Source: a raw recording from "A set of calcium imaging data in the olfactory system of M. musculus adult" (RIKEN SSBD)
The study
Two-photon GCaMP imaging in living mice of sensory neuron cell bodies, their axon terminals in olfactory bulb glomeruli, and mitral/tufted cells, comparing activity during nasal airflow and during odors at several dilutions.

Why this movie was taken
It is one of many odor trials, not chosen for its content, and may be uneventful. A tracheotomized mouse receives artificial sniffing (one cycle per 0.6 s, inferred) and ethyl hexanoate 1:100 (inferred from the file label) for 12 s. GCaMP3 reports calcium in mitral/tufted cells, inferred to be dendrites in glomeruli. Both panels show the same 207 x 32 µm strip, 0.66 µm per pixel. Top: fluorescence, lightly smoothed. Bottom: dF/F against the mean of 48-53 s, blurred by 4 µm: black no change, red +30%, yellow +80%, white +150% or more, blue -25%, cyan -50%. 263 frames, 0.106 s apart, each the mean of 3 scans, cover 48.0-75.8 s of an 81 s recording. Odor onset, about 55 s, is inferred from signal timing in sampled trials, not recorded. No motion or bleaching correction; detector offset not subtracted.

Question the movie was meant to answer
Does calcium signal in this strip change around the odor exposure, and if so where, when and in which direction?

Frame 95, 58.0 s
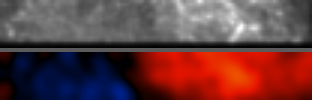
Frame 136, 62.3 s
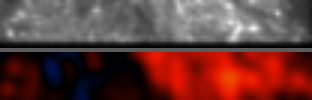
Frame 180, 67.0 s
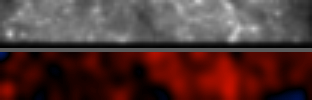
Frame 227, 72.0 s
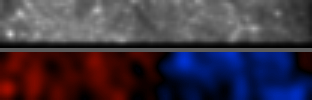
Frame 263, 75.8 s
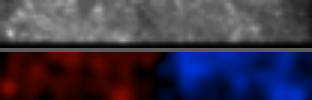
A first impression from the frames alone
The off-response appears to inherit the sniff phase of the on-response. Seen: the on-response starts at 55.1 s and first peaks at 55.3 s. The off-response starts at 67.1 s and is already at 23% by 67.3 s, when the active territory's next pulse was due. Later high points at 68.5 and 69.1 s, and the weak pulse at 73.3 s, lie close to whole multiples of 0.6 s from 67.3 s. Inference: the off-response may not be a free-running intrinsic rebound. Each clean inhalation may drive a glomerulus that has just been released from suppression or made more excitable, or may deliver residual odor. The earlier notes give these times but do not draw this link.

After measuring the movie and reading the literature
After-odor rise keeps time with the sniffs
In four of four trials of one imaged strip, a patch of mouse olfactory bulb that brightens when an odor stops carried a small ripple in step with the artificial sniffs (47 of 50 cycles), much as it did before the odor, but most of the brightening is a smooth swell and the films cannot show whether a sniff sets it off.

What cannot be tested comes first: airflow and valve times were not recorded, the odor lasted 20.0-20.1 sniff cycles, and no movie without airflow or with a shifted offset is available. What starts the off-response is therefore open.

What is seen is clear. When ethyl hexanoate stops, the previously quiet territory rises by 34-41% for seconds in 4 of 4 trials. In trial 21 the neighboring odor-excited territory pulses every 0.5995 s and would next peak at 67.27 s; the off territory climbs from 6% at 66.99 s to 28% at 67.31 s, and the first reader's later high points lie within 0.06 cycle of that train.

Afterward a ripple rides on the hump and its tail: 47 of 50 cycles, over four trials, lie within a quarter cycle of sniff phase. False periods, a smooth hump and phase-randomised traces put through the same processing do not reproduce this (p = 0.001). Nor do motion (at most 0.03 um in phase) or light bleed: the left ripple is weakest when the right territory pulses hardest.

The same territory carried a ripple before the odor at nearly the same phase, 46 of 47 cycles; it shrank about threefold during odor and returned. It is enlarged in 3 of 4 trials, not in trial 23. The plain reading is that the ordinary airflow-driven signal, known from M/T cells, resumes.

The hump is another matter. Its start shifts between trials with the sniff slot, by +0.24, -0.06 and +0.09 s against +0.23, +0.04 and +0.14 s. But four trials give only p = 0.083, alignment disappears at the 25% threshold, and two trials cross 12% earlier in phase than the on-response does. On and off rises are 11.9-12.0 s apart, as expected from an inhalation trigger, or from a valve locked to the pump with any mechanism, including rebound. A small bump in the on territory in the first slot could be clean air or leftover odor.

OFF responses and rebound after odor are known in juxtaglomerular cells, decrement signals in M/T cells, and sniff-dependent offset signals in M/T glomeruli. What may be new is the sniff phase of an off-response in M/T signal, in a single field. The likely source paper could not be read. The reader's observation holds; the inference holds for the ripple, is not shown for the hump, and does not rule out rebound.

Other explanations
A. Intrinsic or circuit rebound timed by valve closure. For: smooth hump, known rebound elsewhere. Against: the ripple follows each trial's sniff phase. Remains open for the hump (about 40%); under 5% for the ripple. 
B. Shared phase by design: valve locked to the pump, or both edges sampling the same phase because 12 s is 19.99-20.07 cycles. Seen: the on-response shifts between trials by the same amounts as the off-response. Not excluded; overlaps A and the inhalation reading. 
C. Residual or falling odor exciting the territory. For: the on territory has an extra bump in the first slot in 4 of 4 trials, 3-17% above extrapolated decay depending on trial and tau 0.25-0.45 s. Against: clean-air pulses there before odor had amplitude 4-7%, or 8-14% peak to trough, so the bump need not be odor. About 20%. 
D. Motion or light bleed. Against: sniff-locked displacement at most 0.14 displayed pixel (about 0.03 um), estimator recovers a synthetic 1-pixel shift, all four sub-strips share hump and phase; left ripple is weakest when right pulses are strongest. Under 5%. 
E. Intrinsic theta: best free period 0.594-0.605 s matches the sniff train. Unlikely, though airflow itself was not recorded.

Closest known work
Nearest: PMC3578271 (passages opened): juxtaglomerular neurons with calcium OFF responses that move with odor offset, and odor-inhibited cells with rebound spiking in 4 of 7. Same: off event and rebound. Differs: interneurons; no sniff phase of off onset in passages read. Left as possibly new: the sniff-phase measurement of an off-response in M/T signal, in one field. PMC6397952 (passages opened): M/T cells signal concentration decrements per sniff; same sniff-by-sniff readout, but 46/49 follow the sign of the change (less firing on a decrease), in awake mice with spikes. PMC3610170 (passages opened): apparent offset responses in M/T GCaMP2 when sniff bursts occur; there sniffing changed, here it is regular. PMC7378796 (passages opened): airflow alone gives sniff-locked OSN and M/T signals; accounts for the ripple. PMC8059884 (passages opened): M/T suppression usually accompanied by reduced glutamate; no sniff-phased off-response in passages read. PMC5179112 (passages opened): respiration-gated M/T responses, not offset.

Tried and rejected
Against the reading: onset alignment p = 0.083 at every threshold from 6 to 20% and lost at 25% (p = 0.417); trial 23 shows no post-odor gain (0.92) and the lowest locking (PLV 0.57, 10/12); trial 21 has best free period 0.83 s over 67.3-71.5 s; swapping sniff phases between trials lowered the ripple in two of three swaps (0.12, 0.34 from 2.81) but not the third (2.70), because 21/24 and 23/25 have similar phases, so four trials sample few phases. Exponential onset fits were unstable (66.85-67.24 s) and not used. 
Processing: frames average 3 scans over 0.106 s, which blunts 0.6 s pulses and limits timing but does not create a 0.6 s rhythm; detrending did not create it either (false periods, smooth hump and surrogates). The excerpt ends at 75.8 s. 
Motion: first attempt failed, then excluded with a synthetic-shift check; slow drift 0.6-1.7 displayed pixels. One threshold sweep failed on an index error and was rerun.

